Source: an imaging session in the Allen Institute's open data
# A motor cortex neuron that stayed on and stalled its own rewards

A mouse could earn water by activating one neuron in its motor cortex. The neuron produced far more activity than the job needed, but most of it could not earn anything. Four times in 27 minutes it entered an active state lasting 40 to 99 seconds. Because the next trial could not begin until the cell went quiet, these episodes brought the task to a halt. In the longest stall the cell stayed on for more than a minute while the mouse licked an empty spout 96 times.

The stalls reveal something that a smoothly running task would hide. This cell has a slow state as well as fast bursts, and it relates to behaviour differently in that state. When quiet, the cell ignored licking. In its active state it rose with bouts of licks, and a neighbour's ordinary lick response roughly doubled.

## The circuit and the experiment

The cells lay 125 micrometres deep in primary motor cortex, at the top of layer 2/3, in a head-fixed male mouse about six months old. Excitatory cells in this layer combine sensory and motor inputs, excite one another and drive the deeper layers that send commands out of the cortex. Here they expressed the calcium indicator jGCaMP8s, whose brightness follows spiking. Fifteen hand-picked cells were recorded about 19 times a second. All response sizes below are percentages of a cell's resting fluorescence, which includes some glow from surrounding tissue.

One of them, the conditioned cell, controlled a motorised water spout. After a start tone, the spout stepped towards the mouth whenever the cell's brightness exceeded a threshold. Nine steps within ten seconds made a hit, and a lick then released water. After every trial, hit or miss, the spout stayed where it was until the cell had been quiet for half a second. Only then did it withdraw for the next trial. The mouse hit on 55 of 100 trials. Its training history is not recorded, but it knew the spout well, collecting water a median of 0.14 seconds after it became available.

This session also included blue photostimulation light after each trial, just before the wait for silence. It typically lasted 2.5 seconds, but up to 16 in the trial after a stall. The records list a brain injection of unnamed material and do not say what the light was meant to act on. No trials went without it.

Other work gives the expected result. In a study of ten mice on this task, the conditioned cell's response roughly doubled within 40 trials, hit rates rose by about 23%, and most surrounding cells changed little ("Functional reorganization of motor cortex connectivity during learning", bioRxiv preprint, 2026). Lingering activity delayed the next trial there too, adding about a second as the mice learned. What follows comes from one session in one mouse, and it departs from that pattern.

## The conditioned cell switched on for a minute at a time

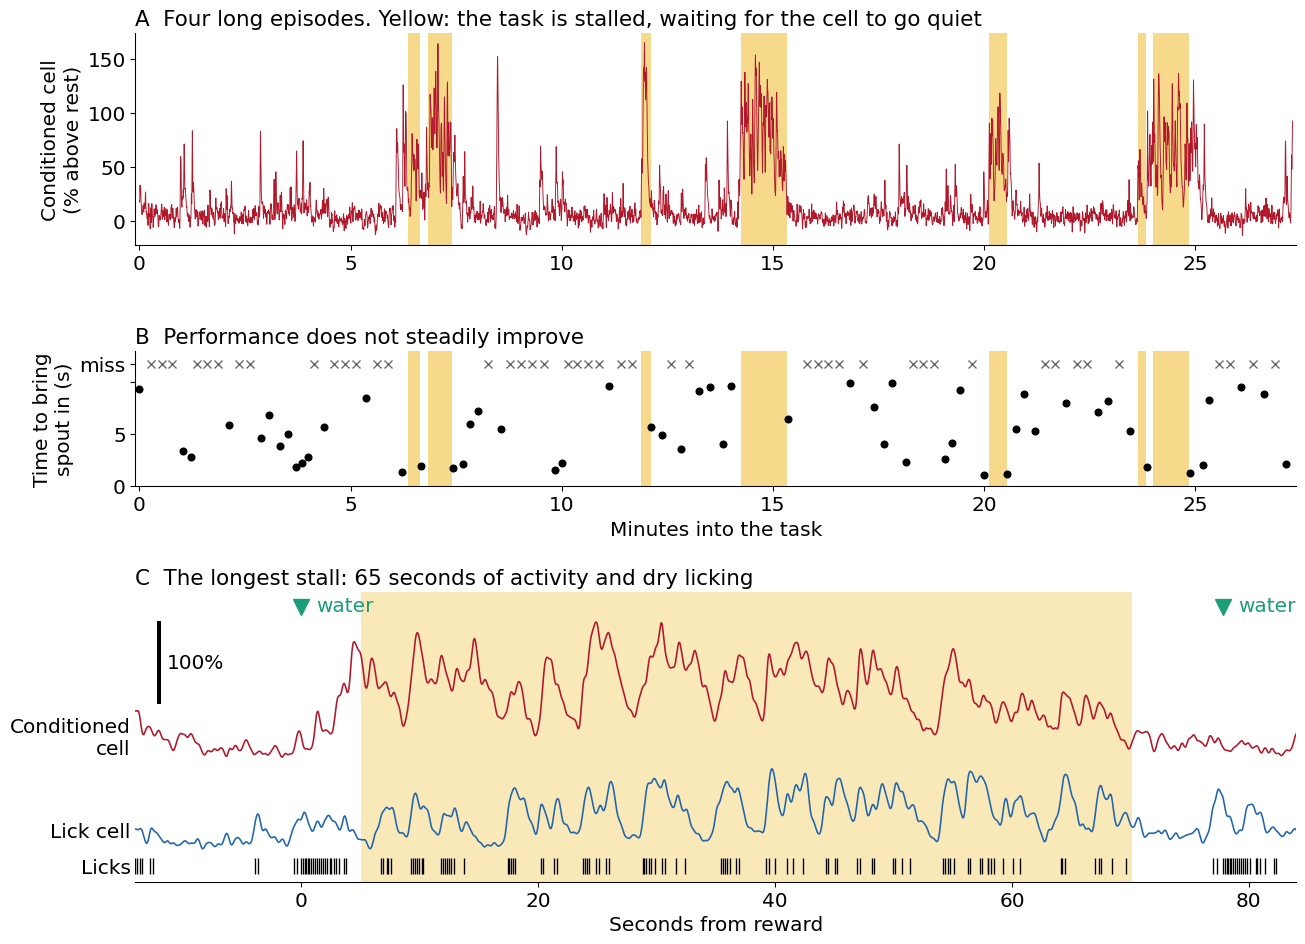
For most of the session the conditioned cell rested, with occasional bursts lasting a second or two. Its four long episodes, near minutes 7, 15, 20 and 24 in panel A, lasted 99, 68, 40 and 97 seconds, counting bursts less than eight seconds apart as one episode. They took up 19% of the session and held 83% of the time the cell spent strongly active, meaning more than 40% above rest. Within the stalls the cell surged irregularly, about once every four seconds, with typical peaks at more than twice its resting brightness.

Little of this activity could move the spout. Only 7% of the cell's strongly active time fell in the response windows, although those made up 45% of the session. Another 71% fell while the task was waiting for silence. Most waits were over within a second, but seven lasted from 11 to 65 seconds and together cost 217 seconds. This imbalance does not show that the cell preferred the waiting period. The rules create it, since activity ends a response window early and prolongs a wait.

The active state did not pay. All nine trials that began within an episode were hits, completed in 1.1 to 2.1 seconds, as expected when the bursts that define an episode also move the spout. Of the other 91 trials, 46 were hits, and they took a median of 5.7 seconds. Yet the stalls cancelled the advantage: the mouse earned about the same either way, 1.8 rewards a minute during episodes and 2.1 outside them.

The task did not create the cell's tendency to stay on. In a patchier recording of five and a half minutes made beforehand, the cell was strongly active 22% of the time, against 14% during the task. It had unbroken runs of up to 11 seconds, episodes of 55 and 35 seconds, and one near-silence of about two and a half minutes. The probable source is a slowly changing input, since repeated surges over a minute cannot be the lingering glow of one burst.

## The cell showed no clear learning

Hits in successive blocks of 25 trials numbered 13, 12, 14 and 16, a rise well within chance. The cell's activity in the response window did not grow with trial number (rank correlation −0.15, p = 0.14). Its resting brightness did climb, by about 17% against 5% in its neighbours, which could easily be mistaken for learning. The experimenter raised the threshold, but no faster than this drift, so it stayed around 30% above rest.

On a minority of trials the cell was tightly tied to the start. Of 26 bursts that arose in a response window after two quiet seconds, ten began 0.75 to 1.25 seconds after the tone, an interval holding only 7% of window time (p < 0.001). All ten trials were hits, and seven lay outside the episodes. So long a delay suggests an action prompted by the start of the trial more than a direct response to sound. These bursts did not become commoner with practice, and outside the episodes the cell's average rise after the tone was only about 4%.

Success came in two forms. On 31 hits the cell produced a clear burst and brought the spout in after a median of 2.6 seconds. Only one of the 45 misses contained such a burst. On the other 24 hits the spout crept in over a median of 7.5 seconds, moved by smaller fluctuations. The threshold sat only about two noise standard deviations above rest, and even on misses the spout typically made five of its nine steps.

This suggests one reason for the lack of learning. Over two-fifths of the rewards followed no large burst, while the cell's greatest activity delayed water. A circuit that strengthens whatever precedes reward would have received a muddled lesson. That explanation is a guess, and an effect of the blue light cannot be excluded.

## Bursts that moved the spout tended to end sooner

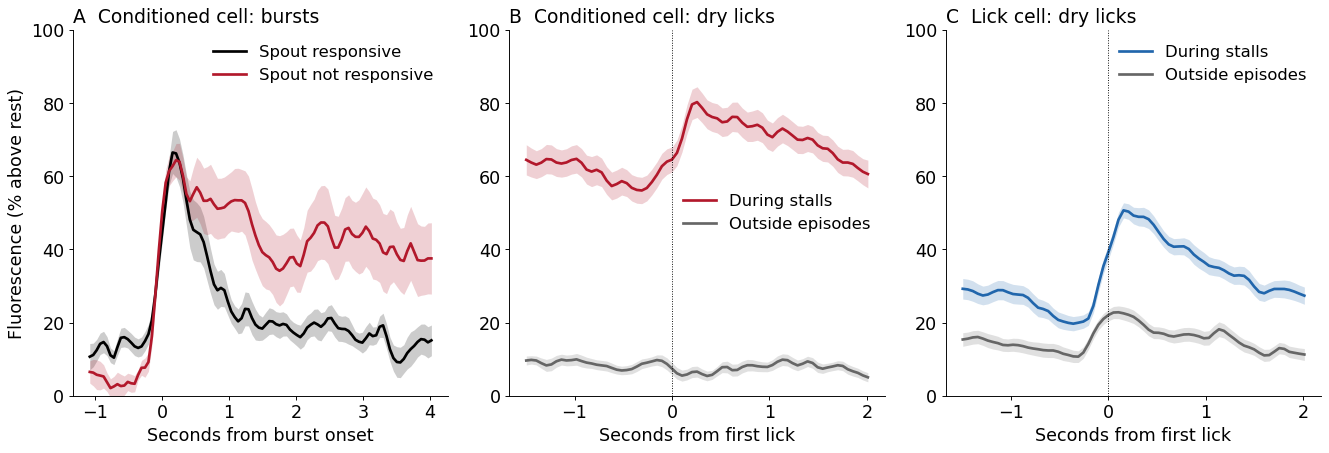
The conditioned cell's bursts reached about 65% above rest whether or not they could move the spout, although those that could rose from a higher level. Their endings differed (panel A; lines are means and shading is standard error). Among bursts that followed at least five quiet seconds, the 22 that began in a response window had fallen to a median of 23% between one and two seconds later. The 16 that began at other times were still at 41% (p < 0.02).

Something about success may turn the cell off. The two kinds of burst parted about 0.8 seconds after onset, when the mouse was typically starting to lick and water was about to arrive. The approaching spout, the switch to licking and the water therefore cannot be told apart as causes. Any of them could withdraw the cell's drive or recruit local inhibition, and a burst that achieves nothing would lack this stop signal.

The evidence is weak. The difference kept its direction but was no longer reliable when bursts were defined at 30% or 50% above rest, or when those belonging to episodes and stalls were left out. The bursts outside response windows mostly began during or soon after the blue light. Reward also failed to end the long state: when the mouse drank during an episode, the cell still averaged 46% above rest.

## Lick responses were larger in the active state

In six of the seven stalls the empty spout remained at the mouth. The mouse made 250 licks in 88 short bouts, typically two licks at a time, about every two seconds. At these bouts the conditioned cell rose by a further 18% of its resting brightness, more than randomly timed bouts would give (p < 0.001). It did so in all four episodes. At 100 unrewarded bouts outside the episodes it did not respond at all (−1%; panel B).

One neighbour, called the lick cell here, followed licking throughout the session. Its response to dry licks was about 10% outside the episodes and 25% during the stalls (panel C). That contrast is inflated, because bouts outside the episodes often trailed close behind other licks. Among bouts of similar length that followed at least a second's pause, the lick cell rose 15% outside and 34% in the stalls, while the conditioned cell still responded only in the stalls. The two cells were correlated at 0.43, the conditioned cell's strongest partnership, and still at 0.34 once the average effect of licking was discounted.

Licks alone do not account for the sustained activity. The conditioned cell averaged 60% above rest during pauses in licking. In the one stall that followed a miss, a shorter event near minute 12, it averaged 82% with no lick registered, although the spout had stopped short and attempts could have gone undetected. Outside the episodes, even vigorous drinking left it near rest.

A simple mechanism would account for this. A slow input holds both cells closer to spike threshold, so that a lick-related input which is normally ineffective in one and modest in the other now produces spikes. There are two rivals. The indicator can report the same extra spikes more strongly when calcium is already raised, and the mouse may have licked differently during stalls, in ways that a contact sensor cannot detect.

## The state reached only a few neighbours

The episodes were not a general brightening of the tissue. The lick cell averaged 20% higher during them, the clearest change in any neighbour. The mouse also began lick bouts three times as often then, and allowing for licks and trial events left a rise of about 13%. One other cell rose by 9%, three fell by 2 to 6%, and the remaining nine showed no reliable change. Six weakly active cells, which should expose any shared background glow, changed by about 1% on average. A uniform surge of arousal is thus a poor description, although no pupil measurement was available to test arousal directly.

Together the neighbours could identify an episode they had not been fitted to, with scores of 0.78 to 0.97 on a scale where 0.5 is chance and 1 is perfect. But about three seconds of the mouse's licking did nearly as well, at 0.78 to 0.86. The neighbours may therefore reflect what the mouse was doing more than the conditioned cell's state.

Movement of the brain does not explain the signal. From one second to the next the tissue typically shifted 0.4 micrometres sideways during stalls, compared with 1.7 during ordinary drinking, when the conditioned cell was quiet. Measured motion predicted 2% of the cell's variance, or 10% once slow drift was removed. In the last episode the image shifted by about five micrometres, and the cell averaged 65% above rest before the shift and 64% after it.

There is one hint that the body was involved. In all four episodes the brain sat about a micrometre from its usual position, in the same direction, as it might if the mouse held a different posture. Posture and body movement are widely encoded in the motor cortex of freely moving rats (Mimica and colleagues, Nature Communications, 2023). The conditioned cell may be reporting a held position or a repeated small movement, but this remains a guess. Ordinary drinking pushed the brain roughly the same way, so the offset could equally result from the spout staying at the mouth.

## The neighbours marked the steps of collecting water

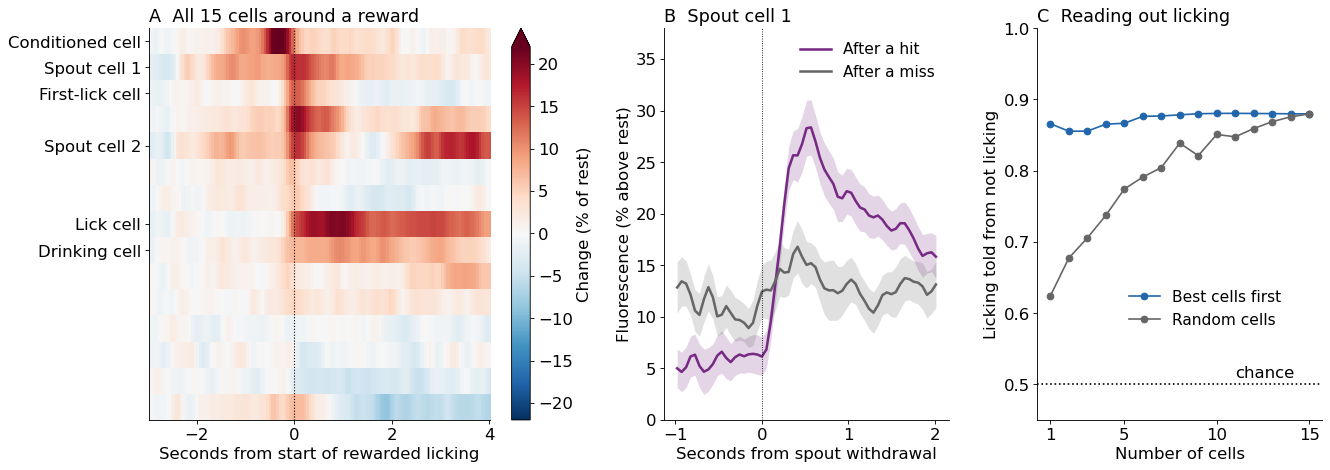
Eight of the 14 neighbours became reliably more active as rewarded licking began (panel A). The conditioned cell came first, as the task requires, peaking about 0.35 seconds before the tongue touched the spout. Four cells with sharp onsets reached half their response 0.13 to 0.16 seconds before contact, and the lick cell at about 0.09 seconds, all too close together to rank. The lick cell stayed active through the roughly three seconds of drinking. Since the tongue is already moving before contact, these leads do not establish that the cells command the movement.

During dry licking in the stalls, the conditioned cell moved from the front of this sequence to the back. Four lick-responsive neighbours reached half their response 0.04 to 0.14 seconds before contact, and the conditioned cell did so 0.09 seconds after it. It more likely followed those licks than launched them, although its rise began before contact.

Some cells distinguished the circumstances of a lick. A first-lick cell gave a brief 10% response at the start of rewarded licking and only 4% at dry licks overall. Yet it gave 13% at 23 premature, unrewarded bouts while the spout was still approaching. It thus marked the first licking of a trial, perhaps a more committed reach of the tongue, and needed neither water nor the spout's arrival. A drinking cell rose 9% during consumption and barely responded to most dry licks, although those bouts were also much shorter. Another cell fell by 7% during drinking.

Information about licking was concentrated in one cell (panel C). On held-out stretches of the session, the lick cell alone distinguished half-seconds with and without licking with a score of 0.87. All 15 cells together reached 0.88, and the other 14 without it reached 0.79. A random cell scored 0.62, and it took about seven random cells to reach 0.8. The smaller responses of the other cells mostly mark the start of a bout, which probably explains why they add so little about whether licking is still going on.

## Two cells responded when the spout left the mouth

Two neighbours, the spout cells in the figure, rose around the start tone. But they reached half their response about 0.2 seconds after the spout began to withdraw, and the tone came only at 0.4 seconds. After hits, when the spout left from beside the mouth, they rose by 18% and 15%. After misses, when it withdrew from farther away, they rose by 4% and not at all (panel B shows the first). The response remained, at 21% in both cells, on the 28 withdrawals after hits with no lick contact within a second and a half.

These cells thus made the start of a trial look different depending on how the last one ended. They could be driven by the sensation of a nearby object moving; in the published version of the task, a pole on the spout lets the whiskers track it. But nearness and recent reward went together, and the responses stayed small (5% and 2%) after the 12 misses that ended within two steps of the goal. Both cells also responded at the start of licking, so they might instead accompany a jaw or tongue movement towards the departing spout that never makes contact. The conditioned cell had no such prompt response to the withdrawal.

## What this session adds

Within 15 cells, upper motor cortex carried signals on two very different time scales. Several neighbours marked the onset of licking and the departure of the spout within fractions of a second. The conditioned cell was dominated by a state lasting tens of seconds, shared in part with the lick cell, and it followed licking only in that state.

Four episodes in one hand-picked cell cannot say how common such neurons are. They do show that controlling a neuron in this task involves turning it off as well as on. This cell could bring the spout to the mouth in little more than a second, but it took up to a minute to fall silent, and its most active periods earned the mouse no extra water.

